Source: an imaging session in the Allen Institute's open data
# Each picture sets its own level of inhibitory activity at the top of visual cortex

In this mouse, the inhibitory neurons just beneath the surface of primary visual cortex swell and subside together over tens of seconds. The swings look like changes in arousal. Yet about half of their variance is set by which picture is being flashed. Three of eight pictures hold these cells at a high level, five hold them low, and a blank grey screen leaves them about as active as the best picture does, or more. Interneurons a tenth of a millimetre deeper swing less with the picture, and respond more to the individual flash and to whether the animal is moving.

The mouse also supplied an experiment of its own. After 44 minutes of steady work it abandoned its task and began to sprint. The interneurons went on reporting pictures and picture changes that the animal no longer acted on.

## The circuit and the experiment

Cortical inhibition comes from several families of cells. Parvalbumin cells inhibit the cell bodies of pyramidal neurons, and somatostatin cells inhibit their dendrites. VIP cells, common in the upper layers, inhibit somatostatin cells. Neurogliaform cells, abundant in layer 1, spread a slow inhibition around themselves. More activity among interneurons therefore need not mean more inhibition of pyramidal neurons.

Here the calcium indicator jGCaMP8s was expressed in inhibitory neurons of all families, so every assignment to a family below is a guess. A column 400 µm wide was imaged at eight depths, about 11 times a second, in one adult male. It yielded 507 cells after 58 probable second views of the same cell were set aside. I call the 266 cells at 28–126 µm **upper cells** (roughly layer 1 and the top of layer 2) and the 190 at 224–292 µm **lower cells** (deeper layer 2/3). The other 51 lay between. Activity is given as percent fluorescence above each cell's baseline (% ΔF/F), and differences in it as points.

For an hour, a natural picture flashed for 250 ms every 750 ms. It repeated for a median of 13.5 s and then changed, and licking after a change earned water. Occasionally a flash was omitted. The pictures were the training set and presumably familiar. Five minutes of grey came before and after the task, and ten showings of a 30 s film ended the session. Responses began within about 50 ms of the recorded flash times, so the stimulus and imaging clocks agree.

Until minute 44 the mouse caught 104 of 112 changes, though it also licked at 23% of repeated flashes that followed a pause in licking. Afterwards it caught 4 of 61, no better than chance. Its median speed rose from 30 to 94 cm/s.

## 1. Upper cells agree on which pictures they favour

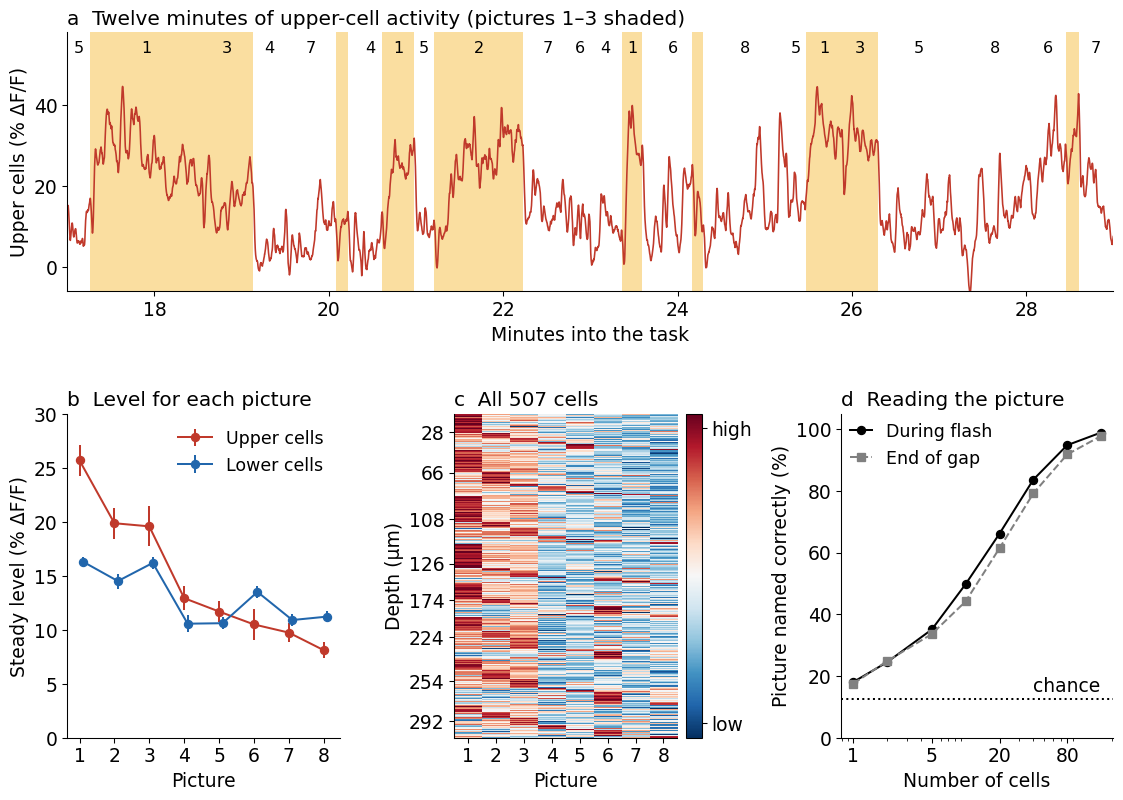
The pictures are numbered by the steady level they produced in upper cells. Picture 1 held these cells at 26% ΔF/F, pictures 2 and 3 at about 20%, and the other five at 8–13% (panels a and b). The difference was just as large at the end of the grey gap between flashes. Picture 1 was the favourite of 53% of upper cells, where an even split would give 12.5%, and 91% were more active for pictures 1–3 than for the rest. Pictures 1 and 2 still led after the mouse quit, though picture 3 lost its advantage. Lower cells leaned the same way over a narrower range, 11–16% ΔF/F, and spread their favourites across four pictures (panel c).

Across 179 runs of a repeated picture, its identity explained 49% of the variance in upper-cell level, and 42% of the smaller variance in lower cells. In upper cells, shuffled identities never explained more than 12%, and running and licking explained 7%. At similar running speeds and without licks, the two sets of pictures still gave 26% and 12% ΔF/F. The effect was nearly three times larger in cell bodies than in the surrounding mesh of processes, so background glow does not account for it.

After a change, the new level took about 2.5 s to develop halfway. Some of this lag belongs to calcium: with its decay allowed for, the estimate shrinks to 1.5 s or less.

Why should so many cells agree? Other work shows that VIP cells prefer low contrast and somatostatin cells high contrast (Millman et al., 2020, eLife). My guess is that the favoured pictures put little contrast on this patch of cortex, and so fail to recruit the inhibition that holds upper cells down. Consistent with this, the cells that most favoured pictures 1–3 also tended to favour blank grey (rank correlation 0.52), and picture 1 evoked the smallest flash-locked rise. Against it, pictures 2 and 3 evoked the largest. The pictures themselves were not available to settle the matter.

The pictures also affected behaviour. The working mouse licked wrongly at 16% of repeats of pictures 1–3 and 29% of repeats of the others. No pupil record was available, so some of the shared level could be a change in arousal that the pictures themselves bring about.

## 2. Beneath the shared level lies a precise and stable picture code

The cells are not copies of one another. In all, 473 of the 507 distinguished among the pictures. From their levels during a single repeated flash, in runs not used to train the readout, 10 random cells identified the picture 50% of the time, 40 cells 84%, and 80 cells 95% (panel d above). Upper and lower cells did about equally well. With the shared level removed, the whole population still scored above 99%. Much of this information lay in each cell's standing level, since the flash-locked rise alone gave 38% with 80 cells.

The code survived the mouse's change of occupation. A readout trained while the mouse worked was more than 99% correct after it quit. The typical tuned cell's profile across the eight pictures correlated at 0.83 between the two periods, against 0.28 for mismatched cells. The single favourite was less secure: 58% of tuned cells kept it, against 24% by chance.

The population also identified the last picture 86% of the time at the end of an omission, more than a second after it had vanished. This need not be memory, because calcium lingers. Indeed, steady levels were useless for naming a new picture on its first flash, whereas the whole population's fast rise to that flash named it 88% of the time.

Interneurons are thought to inherit their tuning by pooling nearby excitatory cells. Modest, fixed differences in what each one pools could be enough to give a code this reliable.

## 3. The response to a missing flash looks like the start of a return to grey

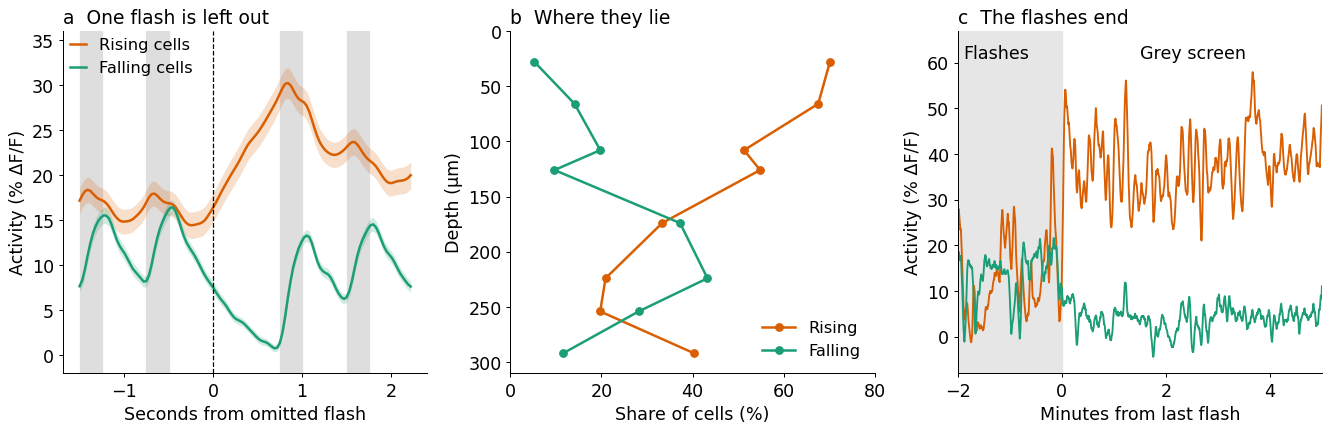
When a flash was omitted, 227 cells (45%) became more active and 108 (21%) less active. Rising cells chosen on half of the 171 omissions climbed by 12 points on the other half (panel a). They made up 69% of cells in the two shallowest planes and about 20% at 224–254 µm. The gradient was not perfect, since their share returned to 40% at 292 µm (panel b).

The climb might signal a violated expectation, but three observations favour something simpler. It began about 240 ms before the flash was due, when nothing unexpected had yet happened. It was no smaller after the mouse quit (12 points, against 10 before). And when the flashes ended for good, the same cells climbed and then stayed high for five minutes, averaging 38% ΔF/F against 17% during the task (panel c). The mouse broke into a run during that climb, but the cells averaged 34% on grey even when it stood. Falling cells did the opposite, dropping from 11% to 4%.

Across cells, the size of the omission response predicted the preference for prolonged grey (rank correlation 0.65). It did so too for the grey period before the task, when no flash had yet been shown that day.

The probable mechanism is release from suppression. The train of flashes holds these cells below their grey-screen level, and each gap lets them begin to recover. VIP cells are known to ramp this way with familiar pictures (Garrett et al., 2020, eLife), and spike recordings show cortical ramps passing uninterrupted through the moment of omission (Nitzan and Buzsáki, 2025, Science Advances). Here the climb did steepen, from about 9 to 18 points per second, around the expected time, so anticipation of the flash is not excluded.

What this session adds is the reach of the effect. It involves two thirds of the interneurons imaged at nominal layer 1 depths, where VIP cells are known to be a minority. Neurogliaform cells may well take part.

## 4. The cells signal a change whether or not the mouse responds

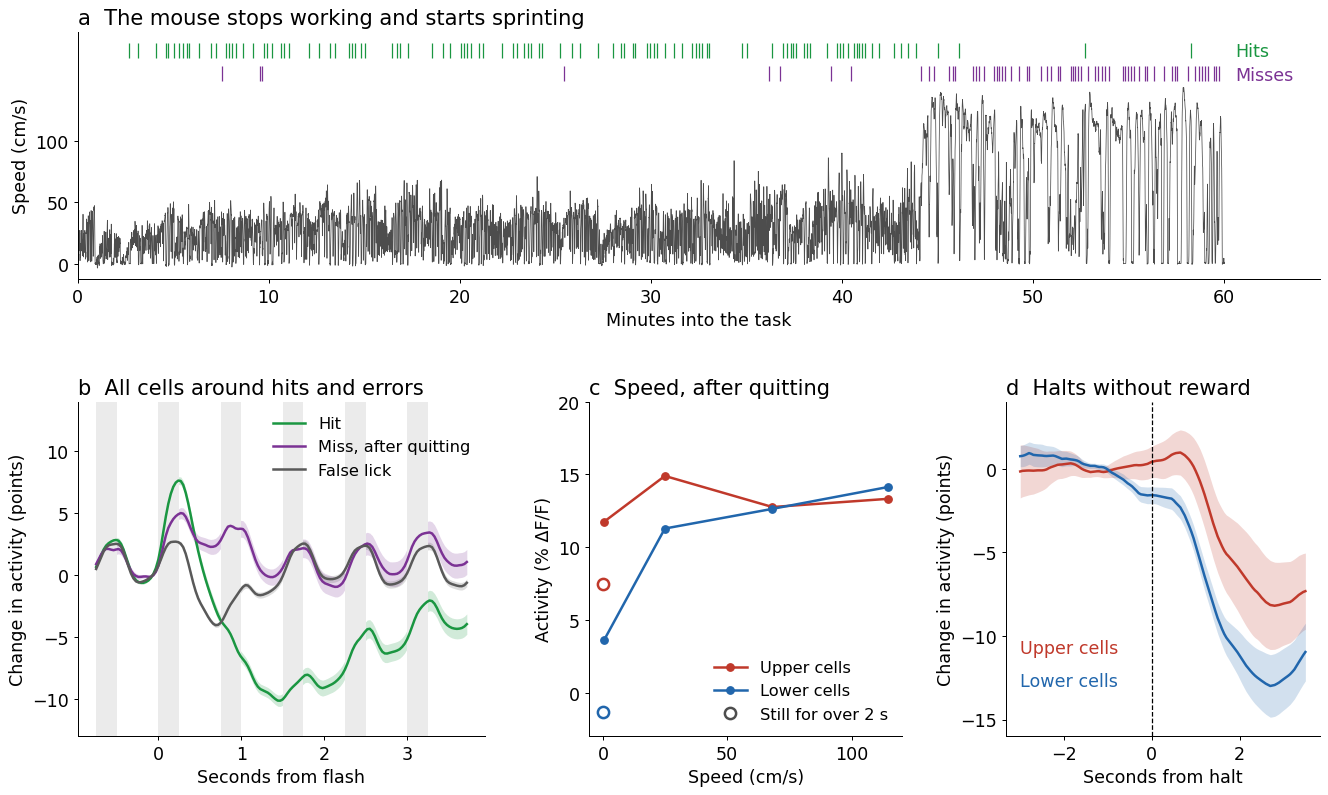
A new picture evoked a rise of 6.1 points across the population, against 2.2 for the repeat just before it. The enhancement was reliable in 284 cells and reversed in only 8. It was about fourfold in upper cells, which responded weakly to repeats, and twofold in lower cells.

The signal was present 100–200 ms after the flash, well ahead of the typical lick at 400 ms. A detector using that early activity, set to be triggered by 5% of repeats, flagged 88% of the changes that the working mouse caught. It also flagged most of the 8 changes the working mouse missed, and 61% of the 57 missed after it quit. It flagged only 6% of the 294 repeats at which the mouse licked in error (panel b shows the average responses). Twenty random cells ranked a change above a repeat 85% of the time, and the whole population 97%.

These interneurons therefore follow the screen far more closely than the decision. The mouse's false licks do not appear to arise from false change signals in this population.

The late misses did evoke smaller responses than the hits, but the decline was gradual. The change response was 7.9 points in the first quarter of an hour, had already faded to 5.5 in the minutes before quitting, and was 5.3 just afterwards. Responses to repeats faded as well. The behaviour switched abruptly (panel a), with no detectable step in the cells' response. The slow fade could reflect either habituation or waning motivation.

The likeliest source of the change signal is adaptation: inputs driven by the repeated picture weaken, and a new picture arrives through fresher ones. Interneurons are known to adapt over seconds, though not all in one direction. During a sustained stimulus, somatostatin responses mostly shrink while parvalbumin and VIP responses grow (Heintz et al., 2022, Nature Communications).

## 5. The cells register moving far more than speed

After quitting, the mouse alternated between standing and sprinting, which exposed an unusually wide range of speeds (panel c above). With the picture's effect allowed for, lower cells sat at 4% ΔF/F when the mouse stood, 11% at 3–45 cm/s, and 14% above 90 cm/s. Most of their range was used up by simply getting under way. Ten lower cells ranked a running moment above a still one 94% of the time, and ten upper cells 77%.

Upper cells gave 12%, 15% and 13% ΔF/F over the same three ranges, but their standing average hides a delayed fall. They were at 18% in the first second after a halt and 7% once the mouse had stood for two seconds, by which time lower cells were at baseline. Between two and three seconds into 16 long, unrewarded halts, upper cells had lost about 8 points and lower cells about 12 (panel d). While the mouse was working, upper cells were likewise lower in pauses away from rewards than at moderate speeds, about 12% against 17%.

Running is known to raise activity in the three main interneuron families during visual stimulation (Pakan et al., 2016, eLife). The early saturation here suggests that these cells, the lower ones especially, receive a signal about state, perhaps cholinergic or relayed by local excitatory cells, with little information about speed. The upper cells' slight peak at moderate speeds may reflect the effort or arousal of starting and stopping, since the mouse mostly passed through those speeds on its way into or out of a sprint.

## 6. Nearly the whole inhibitory population dips while the mouse stops to drink

After a hit, the change response gave way to a broad fall. Mean activity dropped from 15% to 5% ΔF/F about 1.5 s after the change and recovered over several seconds (panel b above). The fall was reliable in 455 cells, or 90%, and only 6 cells rose. Missed changes produced no fall. False licks, for which the mouse braked only briefly, produced a short dip of about 4 points.

The mouse stands still to drink, and this explains much of the effect. The cells' behaviour during the working mouse's unrewarded changes of pace predicted half to two thirds of the dip, at both depths. With unrewarded licking taken into account too, the prediction covered nearly all of it in upper cells. The long halts after quitting, which involved neither licks nor water, produced falls of similar size, though a second or so later.

The dip therefore need not be a signal about reward. A brief withdrawal of the neuromodulatory or feedback drive that accompanies locomotion is a plausible guess, with licking perhaps hastening it. Movement of the brain out of focus is a less likely cause, because the surrounding mesh of processes dimmed too, and the dip persisted in 374 cells when that glow was subtracted in full.

## 7. A film excites the upper cells once, then paces the mouse

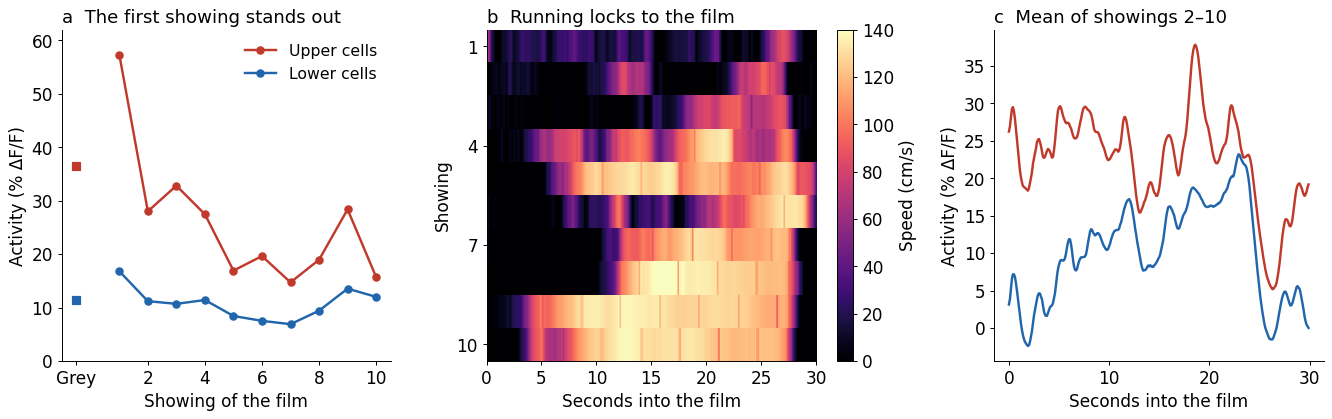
The first showing of the film drove upper cells to 57% ΔF/F, well above any earlier half-minute of the session. They had been at 37% on the preceding half-minute of grey, and averaged 23% over the next nine showings (panel a). The first showing beat the average of the later ones in 94% of upper cells. Lower cells went from 17% on the first showing to 10% on the rest. Running is an unlikely cause, since upper-cell activity roughly halved between the first two showings even when only moments of movement were compared.

The same film thus first lifted upper cells above their grey-screen level and then held them below it. This resembles the known switch of VIP cells from being driven by novel pictures to being suppressed by familiar ones (Garrett et al., 2020), here compressed into a minute. It was a single event, however, and the mouse may have seen the film before. Startle at its onset would look similar.

Unexpectedly, the mouse's running locked to the film. In all ten showings it came to a halt between 27.4 and 30.2 s after the start, often from more than 100 cm/s (panel b). Its speed profiles correlated at 0.47 between showings, higher than in any of 2,000 random time shifts.

The interneurons moved first. Between 22–24 s and 25–27 s, their mean activity over all ten showings collapsed from 26% to 7% ΔF/F, and 91% of cells fell (panel c shows the last nine). The mouse was still at full speed, averaging 91 and then 101 cm/s. This collapse, which was barely present on the first showing, cannot be a result of stopping. Probably one passage of the film both withdraws drive from this patch of cortex and prompts the halt, and nothing here shows that one causes the other. It does mean that a response which repeats with a film can be part vision and part behaviour.

## What the session suggests

In this one column of one mouse, inhibitory activity has a fast part and a slow part. The fast part reports each flash, its identity and whether it has changed, largely regardless of what the animal does about it. The slow part follows both the picture and movement, in proportions that differ with depth. Lower cells swing most with whether the animal is moving. Upper cells rest high on a blank screen, and the pictures pull them down by characteristic amounts, their favourite least of all.

If the upper cells are mostly VIP and neurogliaform cells, each picture would set a different standing balance of inhibition on the pyramidal dendrites that receive feedback in layer 1. That remains a hypothesis. Testing it needs the cells' molecular identities and a recording of the pyramidal neurons they act on.

